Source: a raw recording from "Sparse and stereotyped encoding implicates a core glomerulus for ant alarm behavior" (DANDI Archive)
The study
The authors image odour-evoked calcium responses in the antennal lobe, the brain's first smell centre, of living clonal raider ants (Ooceraea biroi). They ask how alarm pheromones are represented across its glomeruli, and how alike this is between individuals. Ants were given alarm pheromones, general odorants or paraffin oil (negative control).

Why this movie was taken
It is one of many recordings, from the unilateral alarm pheromone set, and was not chosen for what it shows. A worker 97-104 days into adulthood received the alarm pheromone 4-methyl-3-hexanol (48%) from 2.3 to 7.3 s. Olfactory sensory neurons express GCaMP6s (ObirOrco-QF2, 15xQUAS-GCaMP6s), brighter when calcium rises. Two-photon imaging of the right antennal lobe; up is lateral, right is anterior (the picture may be rotated or mirrored). Left panel: fluorescence, dim planes brightened. Right panel: largest rise over the first two volumes, black (0% or less) to white (+170%); falls are not shown, and movement or depth drift can cause speckle, patches or bright edges. Each frame is a maximum projection of 8 of 33 planes (35-140 µm deep, 15 µm apart), so depth is lost; sideways movement was corrected per plane. 40 frames, about 1.2 s apart, 0 to 47.18 s; 0.385 µm per pixel.

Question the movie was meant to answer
Does fluorescence in the antennal lobe change around the odour pulse, and if so where, when and for how long?

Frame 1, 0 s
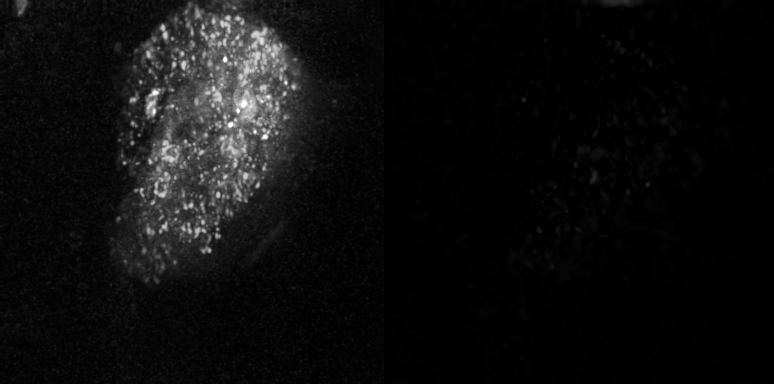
The antennal lobe is waiting, before any odour, with its olfactory sensory neurons at resting calcium. These neurons sit in the antenna and send axons into the lobe, the elongated body seen here. In ants, as in other insects, axons of neurons sharing a receptor are thought to converge on the same glomerulus, where they synapse onto projection neurons and local interneurons. Clonal raider ants have roughly 500 glomeruli, so an odour is represented by which of them become active. Only the Orco-expressing sensory neurons carry GCaMP6s, so the signal reports calcium in their axons and terminals, the lobe's input rather than its output.

The pulse of 4-methyl-3-hexanol tests which inputs this alarm pheromone recruits. Receptor binding should depolarise the neurons, and spikes reaching the terminals should open calcium channels.

Resting GCaMP6s already outlines the lobe, with many bright puncta over a diffuse glow; the puncta are probably axon swellings or reporter accumulations, and their brightness need not mean activity. Depth is collapsed, so individual glomeruli are hard to separate. The change map shows only faint, scattered flecks, as expected from a frame that belongs to its own baseline, and the rim at the lobe's lateral edge is more likely movement than a response.

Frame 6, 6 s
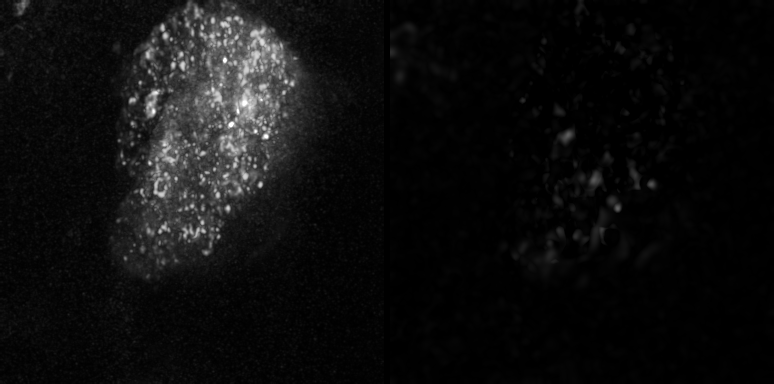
The lobe shows no convincing sensory input by 6 s, although 4-methyl-3-hexanol has nominally been flowing for almost 4 s. Small patches of GCaMP6s increase in the medial half are strongest around 4 s and weaker by 6 s, with the pulse still on. The brightest, a close pair toward the medial-anterior side, is already rising at 1 s, before the odour, so the odour cannot have started it.

Brain movement in depth explains these patches better than recruitment. Terminals sharing an activated receptor should brighten together across a whole glomerulus, but these patches are the size of single puncta, and the raw puncta beneath them change or disappear. A streak outside the medial-anterior edge strengthens before the odour and later fades, while by 6 s one posterior patch has faded and another has appeared nearby. Most of the lateral lobe shows only weak speckle. A very weak early input hidden by this movement cannot be excluded, but the sensory terminals are still essentially at rest.

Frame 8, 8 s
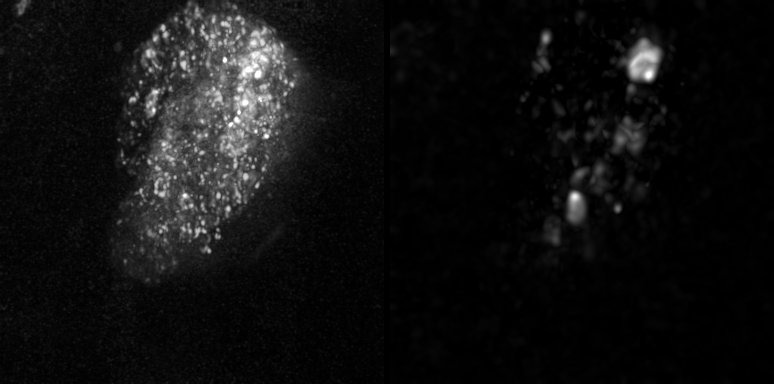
A small set of glomeruli is now receiving strong sensory input. GCaMP6s rises in a compact territory about 13 µm across in the lateral-anterior lobe at about 7 s and intensifies by 8 s, when the raw fluorescence there is about 30% brighter. A second, oval territory in the medial half appears only at 8 s, while a weaker patch between them builds over both volumes. A small beaded patch at the posterior edge of the lateral lobe also rises from 7 s; it could be another input, but it has no clear glomerular outline. Sensory axons at the main sites are probably firing and admitting calcium through presynaptic channels. Bounded territories growing in place fit activated glomeruli better than brain movement, and most of the lobe stays near baseline.

The rise begins near the end of the nominal pulse, about 5 s after it opened. Transduction and GCaMP6s kinetics are too fast to explain this, so slow odour delivery is likely. In the same group's setup, air was redirected through the odour vial 3 s after the trigger (PMC11265976), though whether the times given here already include such a delay is unknown. A response to odour offset is unlikely, because two other ants given this odour at this concentration begin to respond at about 5 to 6 s, before the nominal pulse ends.

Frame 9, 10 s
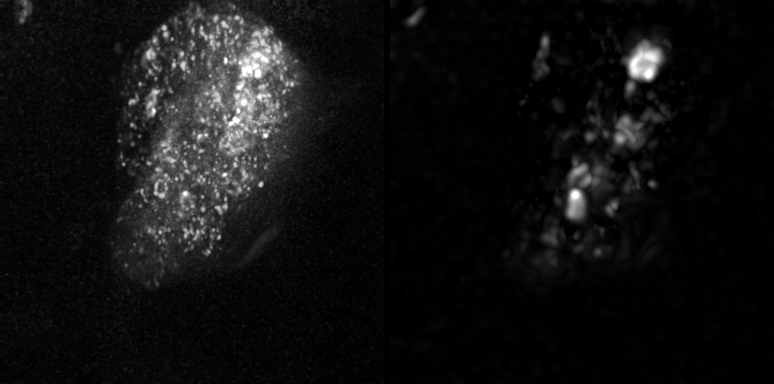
The same few glomeruli are still under strong sensory drive about 2 to 3 s after the nominal end of the pulse, and most are still gaining calcium. Terminals in the lateral-anterior glomerulus have gained more GCaMP6s signal, and the raw fluorescence there is brighter too. The oval medial territory rises by about a third, the patch between it and the lateral-anterior site also strengthens, and a patch bordering the oval's lateral side more than doubles, perhaps a neighbouring glomerulus being recruited. Lingering odour around the antenna would keep receptors occupied, and slow GCaMP6s decay would prolong the signal; these frames cannot separate the two.

The lateral-anterior territory rises in a ring around a weaker core. In some other insects, sensory axons end mainly in a glomerulus's outer layer, but uneven resting fluorescence could produce the same pattern.

The brain has probably also shifted in depth: the streak outside the medial-anterior edge is back, structures far outside the lobe changed, and puncta rearranged. Weak new patches toward the medial end are therefore doubtful, whereas the two strong territories kept their place and outline.

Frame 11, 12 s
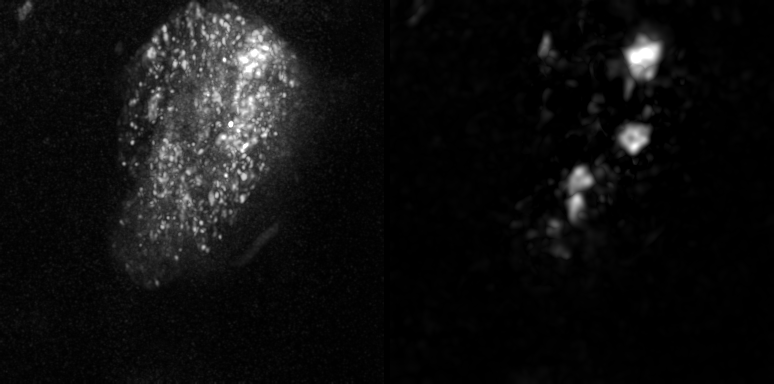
Sensory input persists in a few glomeruli almost 5 s after the nominal end of the pulse, and the active set now looks clearer. The weak patch between the lateral and medial sites gathers into a bounded territory about 11 µm across by 12 s, probably a glomerulus whose GCaMP6s rise had been obscured. The lateral-anterior terminals stay strongly active. In the medial pair, the oval territory holds through 11 s and then dims, while its lateral neighbour strengthens slightly.

This divergence cannot be read as different firing in the two inputs. The raw puncta rearrange between 11 and 12 s more than at almost any other step so far, as speckle across the lobe falls, suggesting the brain has shifted in depth, perhaps back toward one of its baseline positions. That alone could sharpen the middle territory and dim the oval without any change in firing.

The middle territory has a weaker core, consistent with terminals in an outer layer, but the lateral-anterior ring has largely filled in, so that interpretation remains tentative.

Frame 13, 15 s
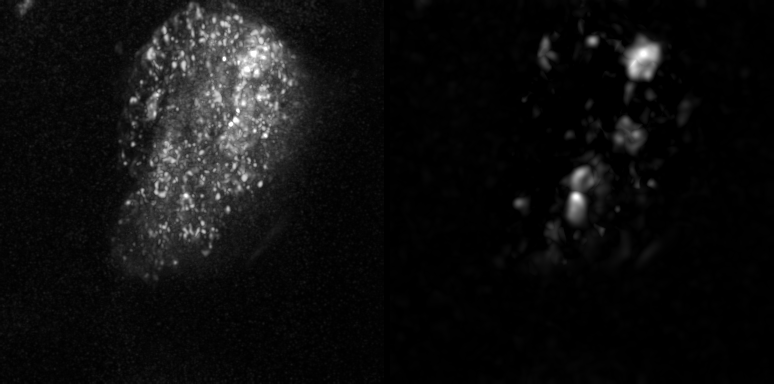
Sensory input to the same few glomeruli persists about 7 s after the nominal end of the pulse, with no clear spread to others. GCaMP6s in the lateral-anterior terminals stays high at 13 s and is lower by 15 s, when the raw fluorescence there is dimmer too. This may be the start of calcium recovery, as odour clears or the neurons adapt.

The other sites do not decay together. The middle glomerulus strengthens slightly at 13 s and then drops sharply, while the oval medial one shrinks at 13 s and rebounds by 15 s; its lateral neighbour weakens modestly. Mutual inhibition between glomeruli could produce such a trade-off, but the raw puncta rearrange at the same step and at 15 s look somewhat more like those at 8 to 11 s, when the oval was also strong and the middle site weak. The brain has therefore more likely shifted in depth, moving each glomerulus in or out of widely spaced planes, so these fluctuations cannot be read as firing.

A compact spot appears abruptly near the lateral edge at 13 s. It matches a single raw punctum, so it is probably a swelling rather than a new glomerulus.

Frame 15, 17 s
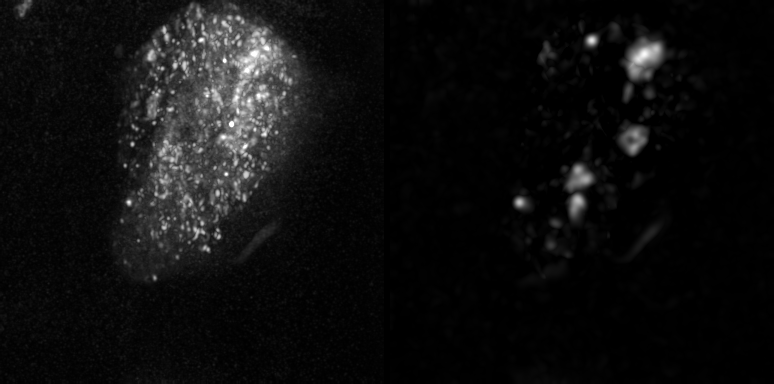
Sensory input to these few glomeruli has not ended almost 10 s after the nominal end of the pulse, but calcium recovery has begun at the strongest site. GCaMP6s in the lateral-anterior terminals levels off about a quarter below its 12 s strength, and the raw fluorescence there is also lower. The 17 s volume resembles the 12 s volume in its puncta, so depth is unlikely to explain the whole loss.

The middle glomerulus regains some of its bounded signal by 17 s while the oval medial one dims, reversing their exchange at 15 s. The raw puncta rearrange at that step, now matching 12 s rather than 10 s, and the streak outside the lobe has returned since 16 s. Depth movement therefore explains the seesaw better than alternating inhibition, and the middle terminals probably stayed active throughout. Their weaker core can be seen again, as at 12 s, which fits axons ending in an outer layer, though uneven resting fluorescence would also recur at the same depth.

A small spot at the posterior-medial edge strengthens from 16 s where a single raw punctum brightens; it is probably a swelling moved into a plane, not a newly recruited glomerulus.

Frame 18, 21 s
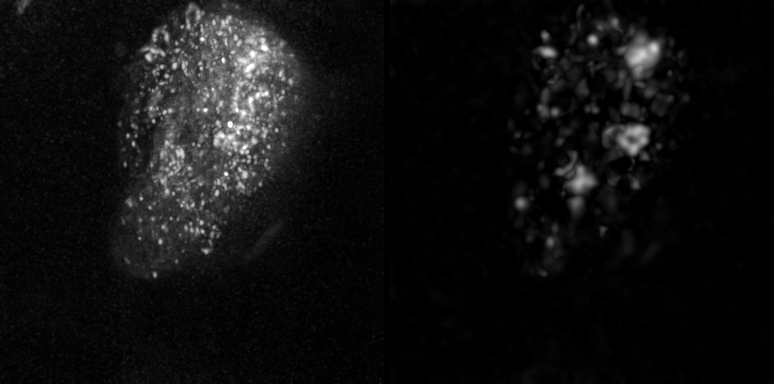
Sensory terminals in the same few glomeruli still hold raised calcium more than 13 s after the nominal end of the pulse. The lateral-anterior territory shows a modest fall in GCaMP6s signal at 19 and 21 s, possibly slow recovery, while the lateral member of the medial pair roughly holds and its oval partner weakens unevenly. The middle glomerulus swings up, down and up again between 18 and 21 s, more like depth flicker than changing drive.

The many small patches that appear across the lobe at 19 s and multiply by 21 s are probably not new recruitment. The raw puncta change shape and rearrange, and the streak outside the lobe fades at 21 s, so the brain has likely moved to a different depth. The middle glomerulus's new posterior lobe and the curved patch beside the medial pair appear at that step and are equally doubtful.

The middle territory's weaker core survives this shift, as an outer layer of terminals would. However, the raw fluorescence at its centre lies below its resting level while the rim is brighter, so puncta displaced from the centre could also weaken the core. A faint band linking it toward the medial pair at 18 to 19 s could be an axon bundle, but it fades by 21 s and may also reflect movement.

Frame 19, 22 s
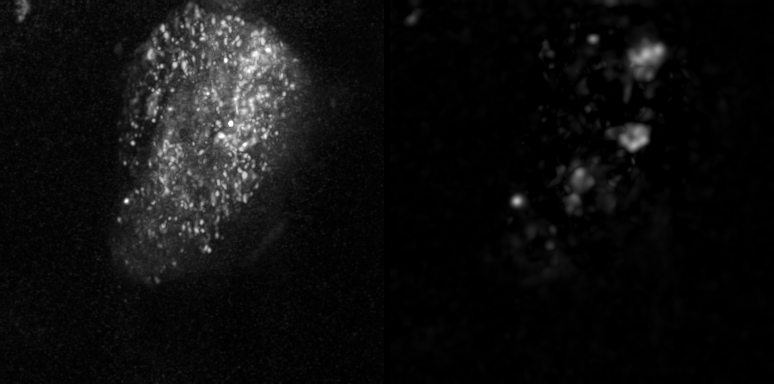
The antennal lobe keeps its sparse pattern of sensory input almost 15 s after the nominal end of the pulse. Nearly all the small patches that spread across the lobe at 21 s fade within one volume, while the established glomeruli stay. That selective loss, with the raw puncta rearranging again, supports brain movement rather than brief recruitment of many glomeruli. The curved patch beside the medial pair and the middle glomerulus's posterior lobe fade too, so neither is a convincing new site.

Terminals in the middle glomerulus keep most of their GCaMP6s signal and its weaker core. The lateral-anterior terminals lose about a quarter of theirs in this one volume, and the raw fluorescence there dims too. Calcium recovery as odour clears or the neurons adapt may contribute, but so abrupt a step coincides with the depth change and cannot be read as firing alone. The same applies to the larger drop in the medial pair's lateral member.

The posterior-medial spot brightens as a single compact raw punctum, still more like a swelling in focus than a glomerulus.

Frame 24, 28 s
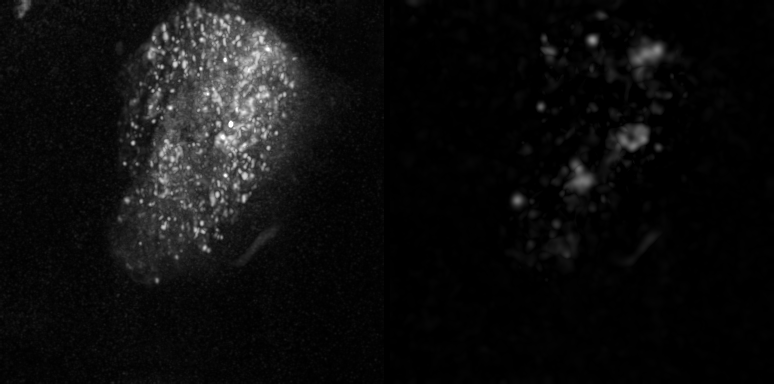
Sensory drive to the active glomeruli is slowly waning, though it has not ended almost 21 s after the nominal end of the pulse. GCaMP6s falls in the lateral-anterior terminals, mostly after 24 s, and reaches about half its peak near 25 s; the middle glomerulus declines more gradually. The puncta at 23 and 28 s resemble each other closely and the streak outside the lobe is present at both times, suggesting similar brain depths, yet both sites are dimmer at 28 s. This makes calcium recovery convincing. A decay this long probably reflects lingering odour or continued firing more than GCaMP6s kinetics alone.

The oval member of the medial pair fades to near background by 27 s. Its lateral partner rebounds at 23 s and then dims modestly, so its low signal at 22 s was probably a depth effect. The middle glomerulus keeps its weaker core, still compatible with terminals in an outer layer. Its posterior lobe returns at 24 and 27 s, so it may be a neighbouring input seen only at some depths. The band toward the medial pair also recurs, but whether it is an axon bundle remains uncertain.

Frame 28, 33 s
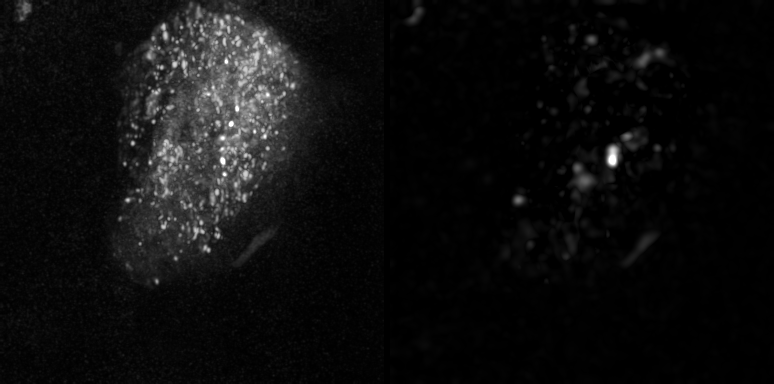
Sensory input to the active glomeruli keeps waning, though traces remain about 25 s after the nominal end of the pulse. GCaMP6s holds in the lateral-anterior terminals until 30 s, then falls by about a third at 31 s and again by 33 s, when the raw fluorescence there has almost returned to rest. The middle glomerulus dips at 29 s, partly rebounds at 30 s and is weaker by 33 s. The medial pair's lateral member falls less. The streak outside the lobe is visible at 28 and 33 s, which favours calcium recovery, but rearranged puncta mean depth movement may account for part of these steps.

A very bright spot appears at 31 s between the middle glomerulus and the medial pair, and its peak shifts medially by 33 s. It is smaller than the glomeruli and matches compact raw puncta, so a newly recruited glomerulus is unlikely. A shift of the whole lobe does not easily explain it either: neighbouring puncta keep their places, and earlier volumes with a similar puncta pattern lack it. Axon swellings or other bright bodies may have moved locally into a plane, or calcium may have surged in them; the frames cannot decide. The spot lies along the earlier linking band, which would fit an axon bundle there, without proving it.

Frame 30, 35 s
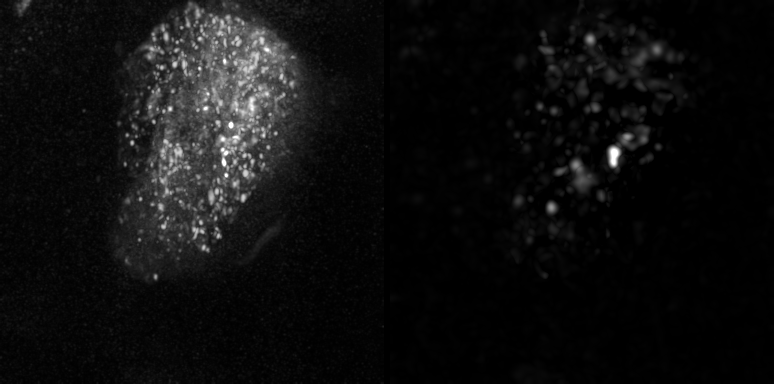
Weak sensory input still reaches the same glomeruli about 28 s after the nominal end of the pulse, with no clear further decline. Terminals in the middle glomerulus regain a little GCaMP6s signal at 34 s, again around a weaker core, and the lateral-anterior site is also slightly brighter at 34 s and about holds at 35 s. The medial pair's lateral member dips at 34 s and recovers at 35 s. These changes are within the usual flicker, so part of the fall seen by 33 s was probably depth movement.

Small patches spread through the lateral half by 35 s as puncta rearrange and the streak outside the lobe drops out of the change map, so broad recruitment is unlikely. The posterior-medial spot fades while another appears nearby, compatible with swellings changing focus.

The very bright spot survives this shift as two joined beads, each matching a raw punctum. Neighbouring axon swellings remain likely, but its persistence makes a sustained local calcium rise harder to exclude.

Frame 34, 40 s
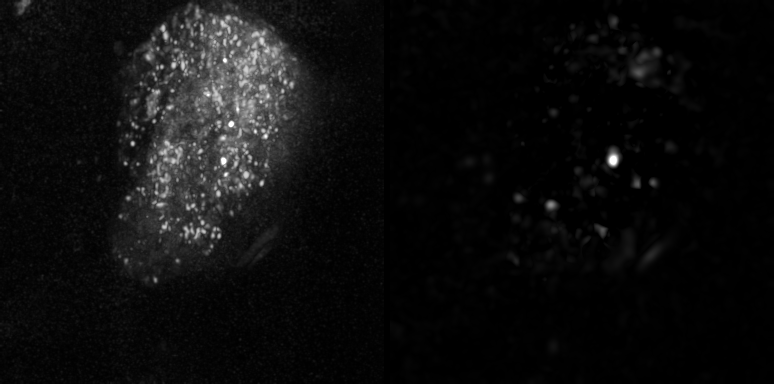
Sensory input to the active glomeruli is now close to the limit of detection, although the lateral-anterior terminals may still hold some raised calcium almost 33 s after the nominal end of the pulse. The middle glomerulus loses its ring of GCaMP6s signal gradually from 36 s, leaving little by 40 s. The medial pair's lateral member holds until 38 s, weakens at 39 s and nearly disappears at 40 s. The gradual part fits calcium recovery as odour clears or the neurons adapt.

The final drop is less certain: speckle across the lobe vanishes and raw puncta rearrange in the same volume, so the brain probably shifted in depth. The lateral-anterior patch stands out more clearly only because its surroundings darken; it is no brighter overall, so there is no sign of renewed firing.

The very bright spot loses its lateral bead while the medial one stays strong, still matching a raw punctum. Its survival through another shift keeps a sustained local calcium rise possible, but an axon swelling displaced since baseline would look the same.

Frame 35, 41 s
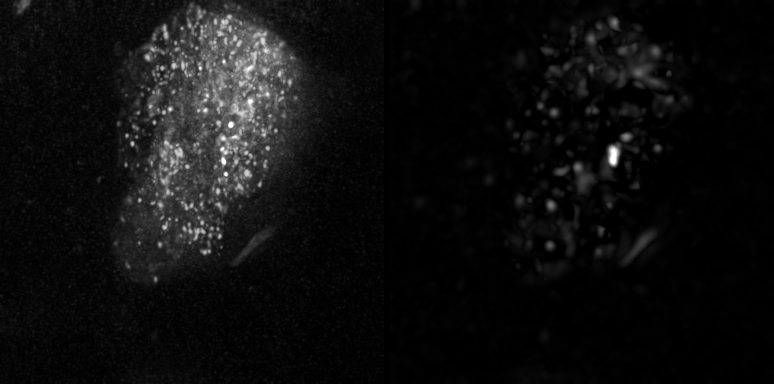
The sensory input to these few glomeruli has nearly faded almost 34 s after the nominal end of the pulse, and this volume gives no good evidence of renewed firing. Speckle returns across the lobe within one volume as raw puncta rearrange and the streak outside the lobe strengthens, so the brain has probably shifted in depth again rather than many glomeruli being recruited together.

The lateral-anterior glomerulus loses its compact patch to a broader, streaky and somewhat stronger signal. The surrounding lobe brightens too, and the pattern matches the glomerulus less well, so any remaining calcium rise there is hard to separate from movement. A faint patch reappears where the medial pair's lateral member lay, suggesting that its near-disappearance at 40 s was at least partly a depth effect. The middle glomerulus does not recover its ring, which fits its earlier gradual calcium decline.

The very bright spot regains its lateral bead, again alongside raw puncta. This reversal with depth favours an axon swelling for that bead; the medial bead hardly changes, so its cause stays open.

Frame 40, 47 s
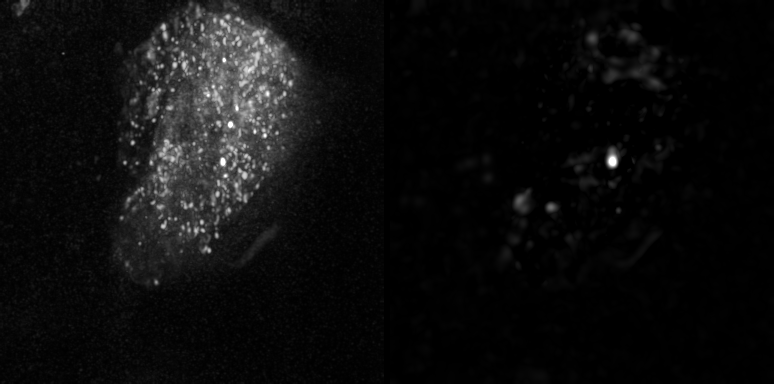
Sensory input to the active glomeruli has returned almost to rest about 40 s after the nominal end of the pulse, and no site holds a rise that can confidently be assigned to its terminals. In the lateral-anterior region, GCaMP6s signal spreads into a band to 44 s, amid speckle and rearranging puncta, then falls to a faint ring and patches by 47 s. The band lies mostly medial to the territory that responded and no longer has its shape, so it more likely reflects depth movement than calcium held or regained in the same terminals. Speckle has mostly vanished by 47 s, as at 40 s, and the puncta resemble baseline again, so the brain is probably nearer its baseline depth. The little signal left there fits completed or nearly completed calcium recovery.

The medial pair's lateral member persists weakly to 44 s and is almost lost by 46 to 47 s, while the middle glomerulus does not recover. A posterior-medial patch appears at 46 s and stays at 47 s, but it arises during a depth shift, so late recruitment is unlikely.

The very bright spot loses its lateral bead again and its medial bead matches a raw punctum. It is compatible with an axon swelling, although its cause remains undecided.

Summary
Olfactory sensory neurons carry odour signals from the antenna into the antennal lobe, where axons sharing a receptor are thought to converge on one glomerulus. GCaMP6s here reports calcium in those axons, the lobe's input. At 0 s the lobe is at rest. The small changes at 1 to 6 s were probably movement. From about 7 s, sensory terminals in a lateral-anterior glomerulus take up calcium, joined by 8 to 12 s by a medial pair and a middle glomerulus; most of the lobe stays near baseline. Calcium is highest at about 11 to 13 s. The lateral-anterior site starts to fall by 15 s, is at half its peak near 25 s and is almost at rest by 33 s in the raw fluorescence. The oval medial site fades by 27 s, and little is left in the others by 40 to 46 s. The seesaw between sites at 13 to 17 s is best explained by depth shifts. The faint lateral-anterior signal after 41 s lies mostly beside the original territory and is probably movement.

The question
Largely answered. Fluorescence rises in about four territories 8 to 13 µm across: one lateral-anterior, one middle and a medial pair. The 7 to 12 s frames show this best, and raw fluorescence also rises at each of these sites. A beaded patch at the posterior edge is a possible fifth. The rise begins near the end of the nominal pulse, outlasts it by at least 15 to 20 s, and mostly fades by 40 s. Exact onset, duration and number of glomeruli are uncertain, because depth shifts alter the signal (21 and 35 s), planes are collapsed and falls are hidden. Two other ants given this odour at this concentration also show a few bounded sites with similar timing, while one given 0.75% shows no comparably strong site. This supports an odour response, but no paraffin oil trial was compared. Few active glomeruli out of about 500 agrees with the sparse responses to related alarm pheromones in this species (PMC11265976).

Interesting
1. Sensory input starts about 5 s after the nominal pulse opens and lasts far beyond it. The other two ants respond at about 5 to 6 s, before the nominal pulse ends, and also decay slowly, so odour offset is unlikely to be the trigger. Delivery delay probably contributes: the same group describes a 3 s delay before air enters the odour vial (PMC11265976), though the given times may already include it. Odour may also linger, or the neurons may keep firing. Measuring odour at the antenna with a photoionisation detector, alongside sensillum recordings, would separate these.

2. The middle glomerulus repeatedly shows a weaker core (12, 17 and 21 s). Sensory axons may end mainly in its outer layer, as in some other insects, and one medial site in another ant also brightens as a ring. Confidence is low to moderate, because raw fluorescence at the middle site's centre falls below rest, so displaced puncta could weaken it. Finely spaced stacks with a presynaptic marker and labelled projection neurons would test it.

3. A very bright spot appears at 31 s and remains at 47 s, matching compact raw puncta. Its medial bead persists through later depth shifts and was absent at similar puncta patterns before, so a shift of the whole lobe does not easily explain it. A swelling or other bright body that moved locally, or a sustained local calcium rise, are both possible. Co-expressing a calcium-insensitive fluorophore and imaging fast, closely spaced planes would distinguish them.

